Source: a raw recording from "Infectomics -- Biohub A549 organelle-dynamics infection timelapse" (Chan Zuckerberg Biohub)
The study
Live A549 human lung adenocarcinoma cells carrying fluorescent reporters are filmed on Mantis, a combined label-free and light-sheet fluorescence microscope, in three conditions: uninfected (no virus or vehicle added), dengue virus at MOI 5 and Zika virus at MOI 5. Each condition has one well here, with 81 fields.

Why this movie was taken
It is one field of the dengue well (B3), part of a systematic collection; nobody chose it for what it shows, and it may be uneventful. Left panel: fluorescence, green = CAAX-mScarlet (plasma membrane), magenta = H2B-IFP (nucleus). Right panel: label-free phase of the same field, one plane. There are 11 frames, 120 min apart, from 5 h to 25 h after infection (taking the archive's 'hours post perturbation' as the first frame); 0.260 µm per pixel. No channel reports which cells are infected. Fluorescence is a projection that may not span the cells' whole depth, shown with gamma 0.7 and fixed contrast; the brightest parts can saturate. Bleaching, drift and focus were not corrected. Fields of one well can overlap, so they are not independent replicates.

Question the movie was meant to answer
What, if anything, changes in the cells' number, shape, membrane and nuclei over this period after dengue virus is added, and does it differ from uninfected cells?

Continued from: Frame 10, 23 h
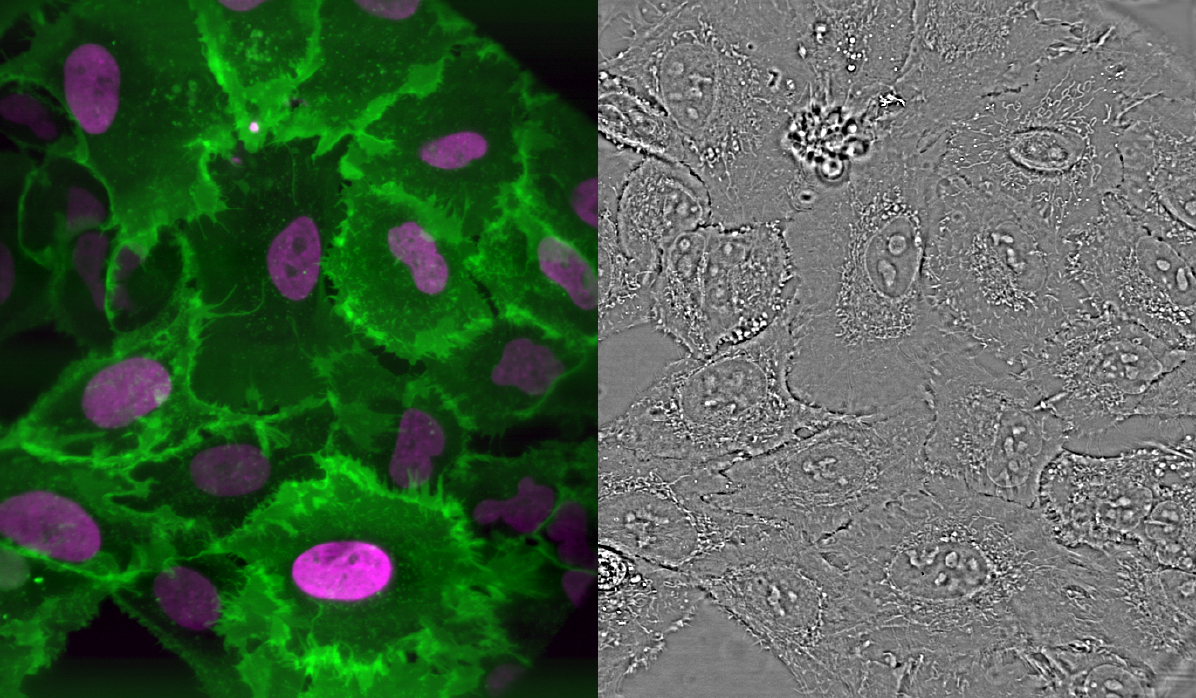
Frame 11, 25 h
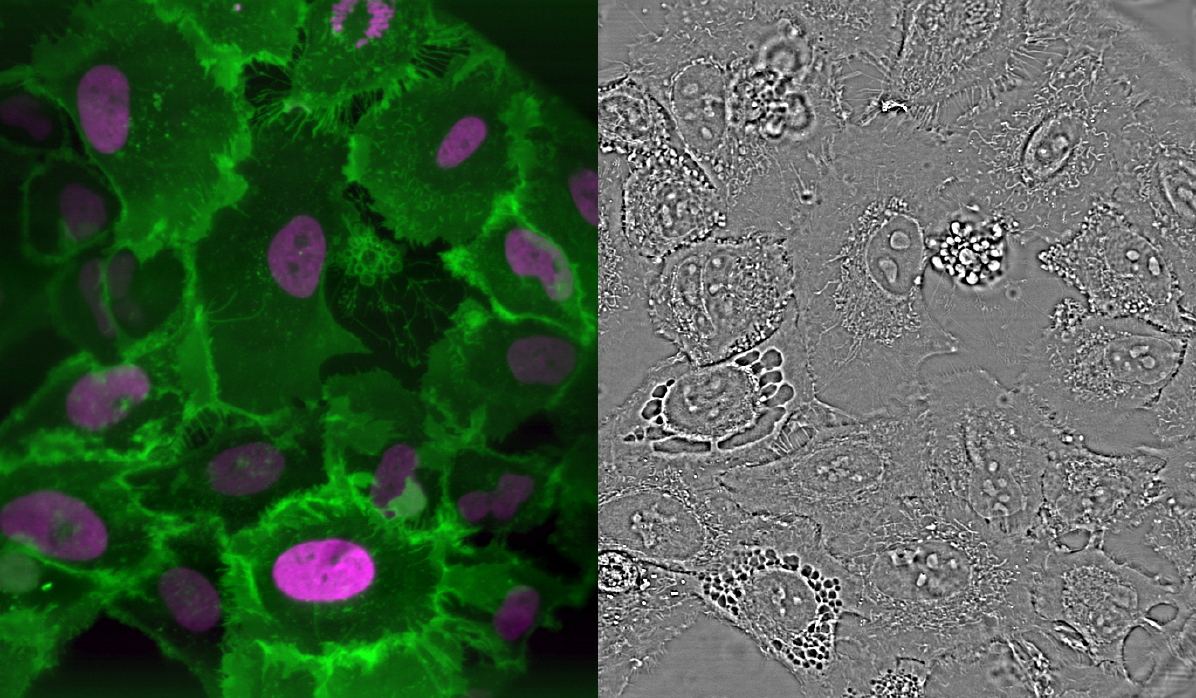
A second cell has died, probably by apoptosis. The flat right-hand daughter that lay nearest the field centre, almost certainly born in the 15–17 h division, has collapsed into CAAX-ringed blebs that are refractile in phase. Branching membrane fibres still mark its former footprint. Its H2B signal is missing, so the nucleus has been lost or lifted above the imaged depth. Neighbours have not yet closed this gap, and its sister stays spread and nucleated.

At least two lower-left cells, one of them the long-followed central cell, have newly filled with large clear vacuoles around nuclei that still contain nucleoli; a third, cut by the lower field edge, shows similar vacuoles. Swollen endosomes or dilated ER could produce these; CAAX does not clearly outline them, leaving their origin open. The related Zika virus causes ER-derived vacuolation in other work (PMC6971992), but general stress can too.

At the upper edge, a cell has entered mitosis, probably prometaphase, with H2B clumped in a ring and retraction fibres below.

Stress and death thus appear late while division continues. Vacuolated cells and blebbed corpses also occur at 25 h in two other dengue fields but not in three uninfected ones, which favours dengue without proving it, as no marker shows infection.

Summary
A549 cells crawl by coupling actin-driven protrusion to myosin contraction and adhesion release. They divide by rounding on retraction fibres that probably guide daughters as they respread. Over 20 h these cells went from sparse islands to a nearly continuous sheet. The central cell spread to 9 h, partly retracted at 11 h, respread by 13 h, then crawled into open space by 19 h. Cells probably divided at the left edge at 7–11 h; on the right, chromosome clumping or alignment at 15 and 21 h was followed by paired daughters at 17 and 23 h. Another cell was in mitosis at 25 h. The upper elongated cell blebbed at 21 h and showed condensed, fragmented chromatin at 23 h, while neighbours covered its space. One daughter of the 15–17 h division collapsed into blebs by 25 h, when at least two lower cells, including the much-followed central cell, and probably a third at the field edge had newly filled with clear vacuoles. Mitosis thus continued after death and stress had become visible.

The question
Number, shape and membrane changed much as in uninfected cells; late death and vacuolation did not. Visible nuclei rose from about 13 at 5 h to about 19 at 25 h, through division plus some movement across the field edges, and three uninfected fields also gained nuclei. In both conditions cells flattened, met and overlapped, CAAX-rich ruffles came and went, and H2B dimmed, so dimming alone is no sign of injury. Clear abnormalities came late: one death at 21–23 h, a second at 25 h, and vacuolation at 25 h. At 25 h, strongly refractile material in phase covered about 1,700 µm² here and 1,100 and 2,700 µm² in two other dengue fields, against roughly 60–560 µm² in the three uninfected fields, which showed no vacuolated cells or blebbed corpses like these. The contrast fits dengue injury, but it rests on one well per condition, a few possibly overlapping fields and no infection marker, so well position, spontaneous death or light stress cannot be excluded.

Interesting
Vacuoles surround intact nuclei in at least two cells at 25 h but were absent from both at 23 h, so they formed within 2 h. Swollen endosomes, macropinosomes or dilated ER could explain them; Zika virus causes ER-derived vacuoles in other work (PMC6971992). I am confident of the vacuolation, unsure of its origin. ER and endolysosomal markers, dextran uptake and dengue NS3 or dsRNA staining, compared with uninfected wells, would test this.

The lower left-edge pair, probably born by 9 h, still lies nucleus to nucleus at 25 h, whereas the daughters born at 15–17 h had separated within 2 h. A CAAX-rich line runs between the two nuclei in every frame, so they are very probably two cells; incomplete abscission could hold them together. Confidence in two cells is high, in the cause low; midbody staining and dye transfer could decide.

The cell dying at 25 h is almost certainly one daughter of the 15–17 h division, while its sister stays spread and nucleated. Sisters may differ in mitotic damage or infection load. Confidence in the lineage is fairly high, because both nuclei barely moved between frames, but in the cause low; a caspase reporter and endpoint viral RNA staining would test it.

